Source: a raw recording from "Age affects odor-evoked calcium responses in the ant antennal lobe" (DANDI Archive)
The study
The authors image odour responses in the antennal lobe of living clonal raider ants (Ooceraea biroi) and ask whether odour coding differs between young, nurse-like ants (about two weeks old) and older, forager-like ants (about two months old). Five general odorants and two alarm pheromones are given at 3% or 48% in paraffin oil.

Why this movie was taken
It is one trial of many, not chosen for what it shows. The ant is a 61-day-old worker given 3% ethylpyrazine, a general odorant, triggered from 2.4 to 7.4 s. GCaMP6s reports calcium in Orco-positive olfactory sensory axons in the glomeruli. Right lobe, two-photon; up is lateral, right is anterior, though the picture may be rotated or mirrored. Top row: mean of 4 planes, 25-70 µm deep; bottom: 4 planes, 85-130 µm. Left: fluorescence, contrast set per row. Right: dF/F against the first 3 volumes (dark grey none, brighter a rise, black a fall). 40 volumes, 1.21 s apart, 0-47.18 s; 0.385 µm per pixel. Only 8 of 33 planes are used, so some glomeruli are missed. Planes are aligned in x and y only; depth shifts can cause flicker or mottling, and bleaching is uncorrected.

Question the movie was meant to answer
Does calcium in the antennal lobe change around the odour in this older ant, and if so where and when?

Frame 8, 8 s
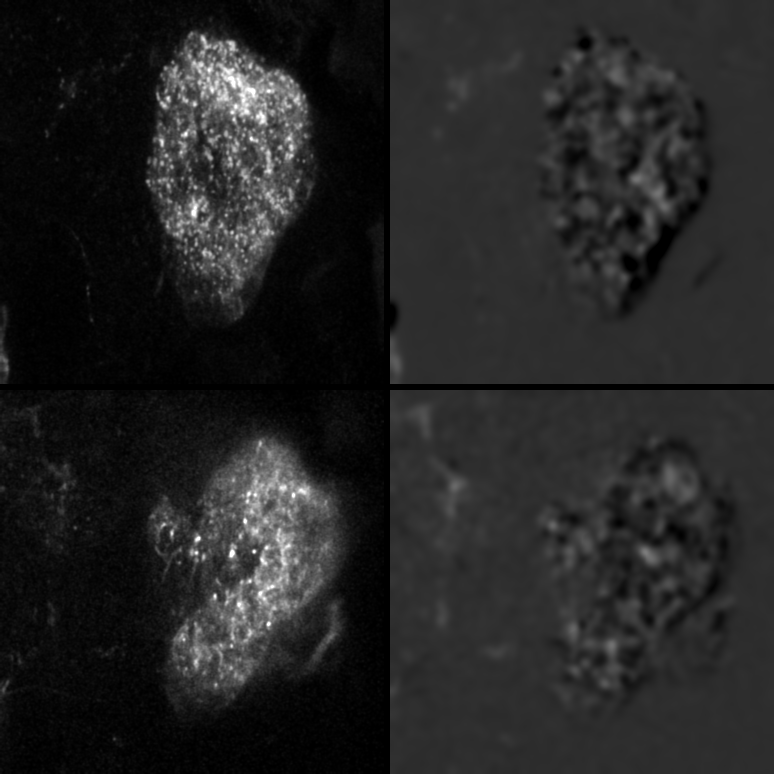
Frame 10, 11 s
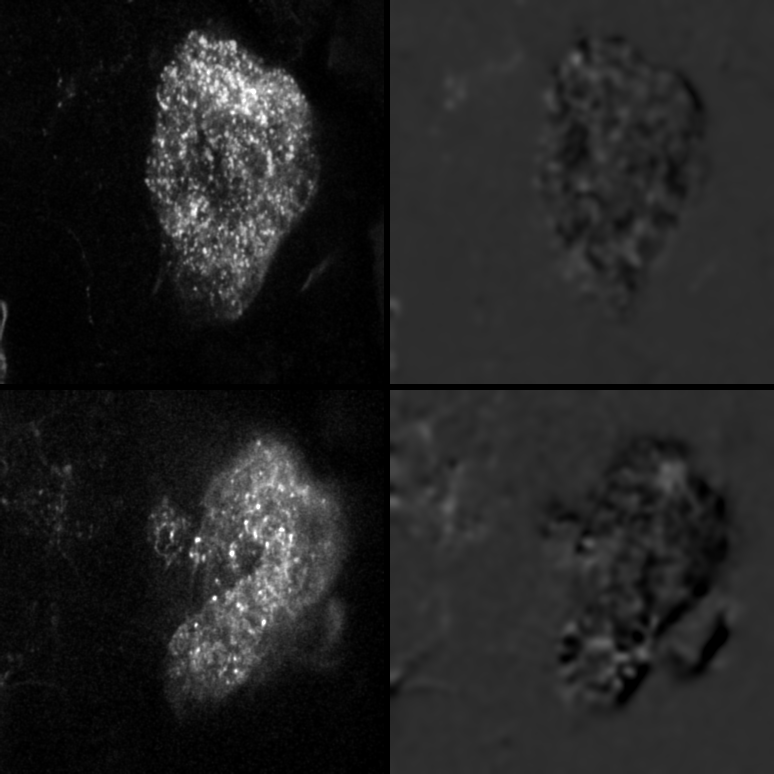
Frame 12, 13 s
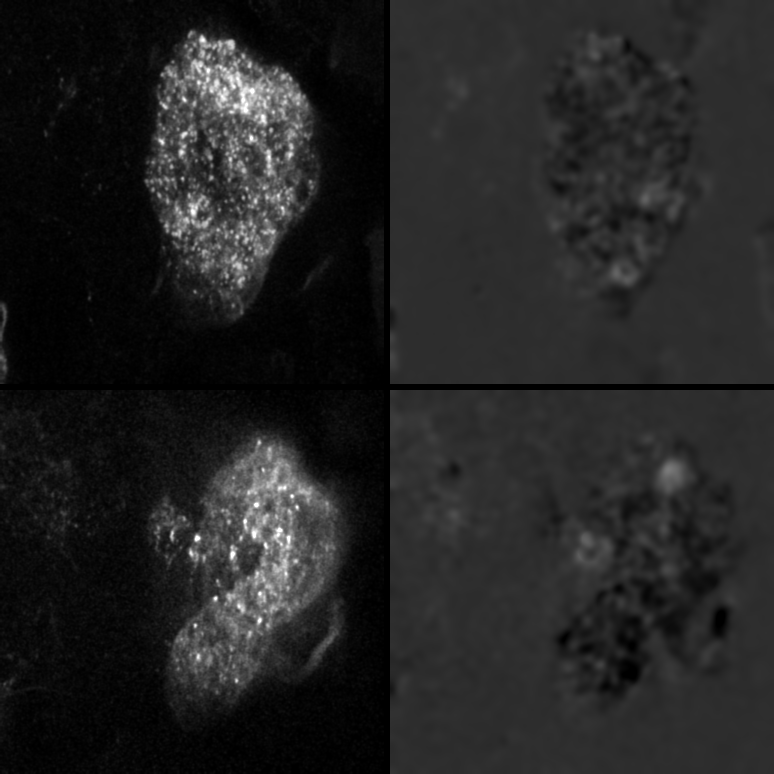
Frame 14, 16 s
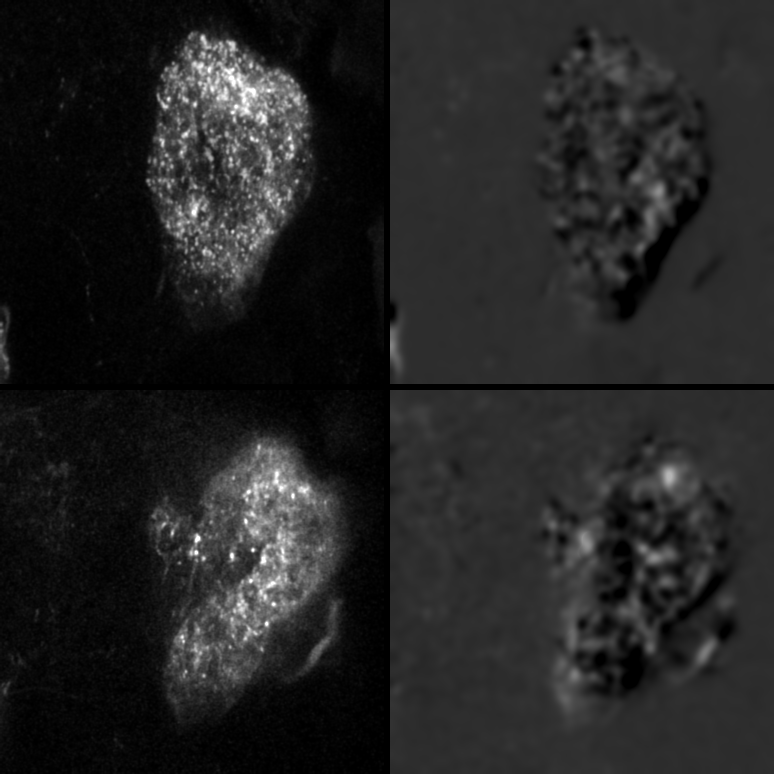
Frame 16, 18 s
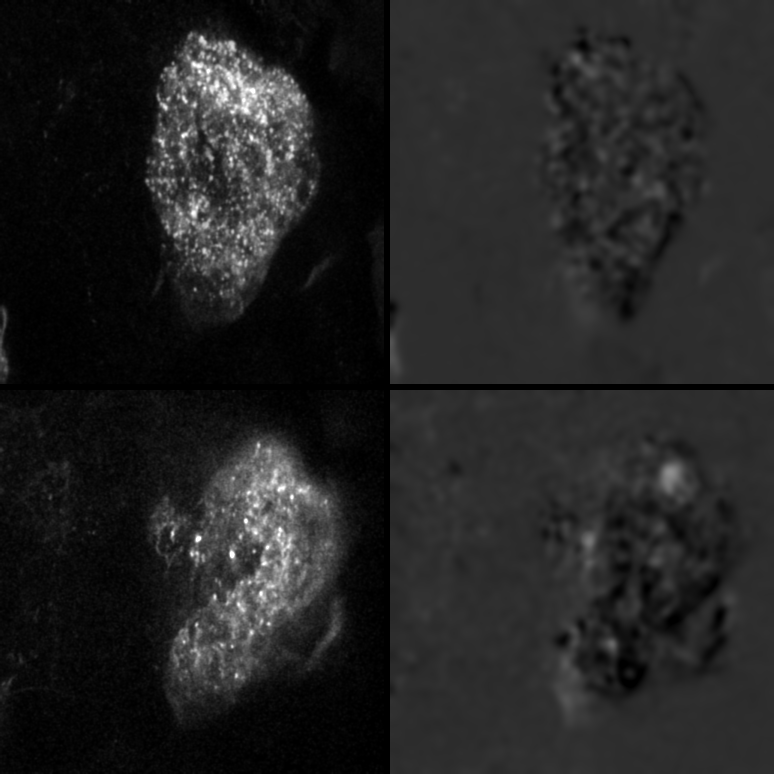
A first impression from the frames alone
One sensory-axon glomerulus carries a rise that appears after the odour and lasts about 40 s. Seen: a compact dF/F rise is clear at 8 s, rounds up by 12-13 s, is strongest around 16-31 s and is still present, weaker, at 47 s, always in the same place. It is clear at 13, 21-22 and 30 s, when nearby mottling is mild. Known: GCaMP6s decays within seconds, so one brief burst would not last this long. Inference: one receptor type's axons may fire in a sustained or repeated way, respond to lingering odour, show an off-response, or release stored calcium. A standing depth offset is the main rival, because the patch jumps and changes shape with brain position.

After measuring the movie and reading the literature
One smell-sensing spot stays lit long after odour
In four of four trials from three older ants, a brief puff of the odour ethylpyrazine was followed by a small bright spot at the outer front of the deep smell centre that was still raised when recording ended about 40 seconds later; why it lasts was not tested.

Two tests this claim needs could not be run: a no-odour or paraffin-oil trial, and registration in depth. The claim is limited accordingly.

Odour-sensing neurons sharing a receptor send their axons to one ball of tissue, a glomerulus. The first reader saw one such site brighten after ethylpyrazine and stay bright to the end.

The rise is there. At the lateral edge of the deep lobe, fluorescence reaches about +0.23 at frame 8 and +0.5 to +0.6 at frames 14-21 while its surroundings stay nearly flat. Site minus surround is positive in all frames 10-40, median +0.41, above the maximum (0.33) of 248 other positions.

It repeats in 4 of 4 ethylpyrazine trials from 3 ants, with 3-SD onset at frame 8 each time and a raised signal in frames 35-40. In the same ant's one isopropanol trial the place shows nothing (maximum 0.03). The weakest case is the same ant's repeat: +0.21 is only about one SD of other positions there, and falls to 0.11-0.12 after removing shared lobe components. The sites in the two other ants were chosen after seeing them, so a common glomerulus is inferred.

Depth movement was the main rival. It modulates the main movie: jitter-fitted motion predicts +0.14 of the late +0.50, and only +0.16 is left in the last five frames. Two other sites there also stay up. Averaging four planes could turn a depth step into a rise, but would not readily repeat place and onset in four trials.

'After the odour' needs correcting. The paper describes a 3 s delay before air is redirected through the odour vial, takes frames 1-5 as pre-response and frames 9-14 as peak. Frame 8 is ordinary delivery latency, not an off-response.

Why it lasts is untested. From 25 s the ring-subtracted signal falls with rough constants of 46-77 s, too slow for GCaMP6s alone (established knowledge). In the isopropanol movie 10 of 12 early peaks are gone by frames 35-40 and 2 are not; in the 48% alarm movie 3 of 4 last. Persistence is therefore not special to ethylpyrazine, and lingering odour, sustained receptor activity and slow calcium clearance all remain open.

The paper counts ethylpyrazine-responding glomeruli and reports none among its six focal ones; the passages read do not describe this time course. Prolonged responses are known in fly sensory axons, and a fly receptor can fire for minutes after a pulse. This is a new case of a known kind. The decisive step is to measure odour at the antenna alongside blank trials in depth-registered volumes.

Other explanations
1. Standing depth offset as sole cause (about 12%). For: first lobe component correlates 0.67 with the main site, and other sites step with depth. Against: four trials share place and onset; isopropanol negative; jitter-fitted prediction 0.14, 0.00, 0.08, -0.05 against late rises of 0.50, 0.21, 0.81, 0.54. Jitter fitting cannot fully remove a slow, different kind of depth drift. It contributes to size in the main movie.
2. Lingering ethylpyrazine at the antenna or in the line (about 40%). For: less volatile than isopropanol (established knowledge); no odour measurement at the antenna. Against, weakly: in the same ant's isopropanol movie, 10 of 12 early peaks are at or below zero by frames 35-40; the other 2 are still at 0.16-0.18, and some of the 12 are probably motion. Not excluded.
3. Slow receptor termination, sustained firing, or slow calcium clearance or store release (about 40% together). Compatible, untested.
4. True off-response (about 5%). The paper describes a 3 s delay before odour redirection, uses frames 1-5 as pre-response and averages frames 9-14 as the peak, so frame 8 is ordinary latency. Whether the metadata trigger time already includes the delay is not clear.
5. Spontaneous event (under 3%): onset is at frame 8 in 4 of 4 trials.

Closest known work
Nearest, PMC11265976 (opened): same recordings and method; reports ethylpyrazine response counts and slower 3-hexanone decay in PGb; not this site's time course. Nearest for the long tail, PMC4735300 (opened in passages): fly receptor Or42b keeps firing for minutes after a 0.5 s pulse, likened there to pyrazine ligands of Or33a and Or59b; fly electrophysiology, other odours, and lingering odour made less likely by testing other receptors. Its pyrazine reference was not identified; PMC3787389 (opened) had no match for pyrazine. PMC5960692 (opened in passages): fly sensory axons show on, off and prolonged calcium responses, most glomeruli back to baseline within 20 s. PMC2841603 (opened in passages): Camponotus projection neurons, some prolonged tonic responses after a 1 s odour, usually seconds. PMC9925048 (search abstract only): locust sensory neurons show several temporal motifs. PMC10334690, tried as the id of Hart et al. 2023 from memory, was not in the open collection. What is left as new: a repeatable lasting ethylpyrazine response at a lateral deep site in ant sensory axons, in 4 trials from 3 ants.

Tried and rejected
Off-response reading: rejected, because onset matches ordinary delivery latency. Pure depth artefact: not favoured, not excluded. Regression on all lobe components: not decisive. The bright medial site (y150,x193) rises to about +2.5 in the repeat trial from frame 10 but only patchily in the main movie; not pursued. A fast-decaying site in the same ethylpyrazine trials, which would argue against lingering odour, gave only noisy candidates (other2 y224,x166: 0.24 falling to 0.00, baseline SD 0.14). In the 48% alarm movie 3 of 4 early deep peaks also last (0.44 to 0.35, 0.42 to 0.25, 0.26 to 0.20 by frames 35-40), so persistence is not special to ethylpyrazine. Projection: the panels average 4 planes 15 um apart and leave depth motion in; this can mix neighbouring depths and turn a depth step into a rise, and neighbours above or below could be counted as one site. It does not readily give the same place and onset in 4 of 4 trials. I measured 8-bit, compressed pictures, so amplitudes are approximate; saturation is about 0.05% of pixels.

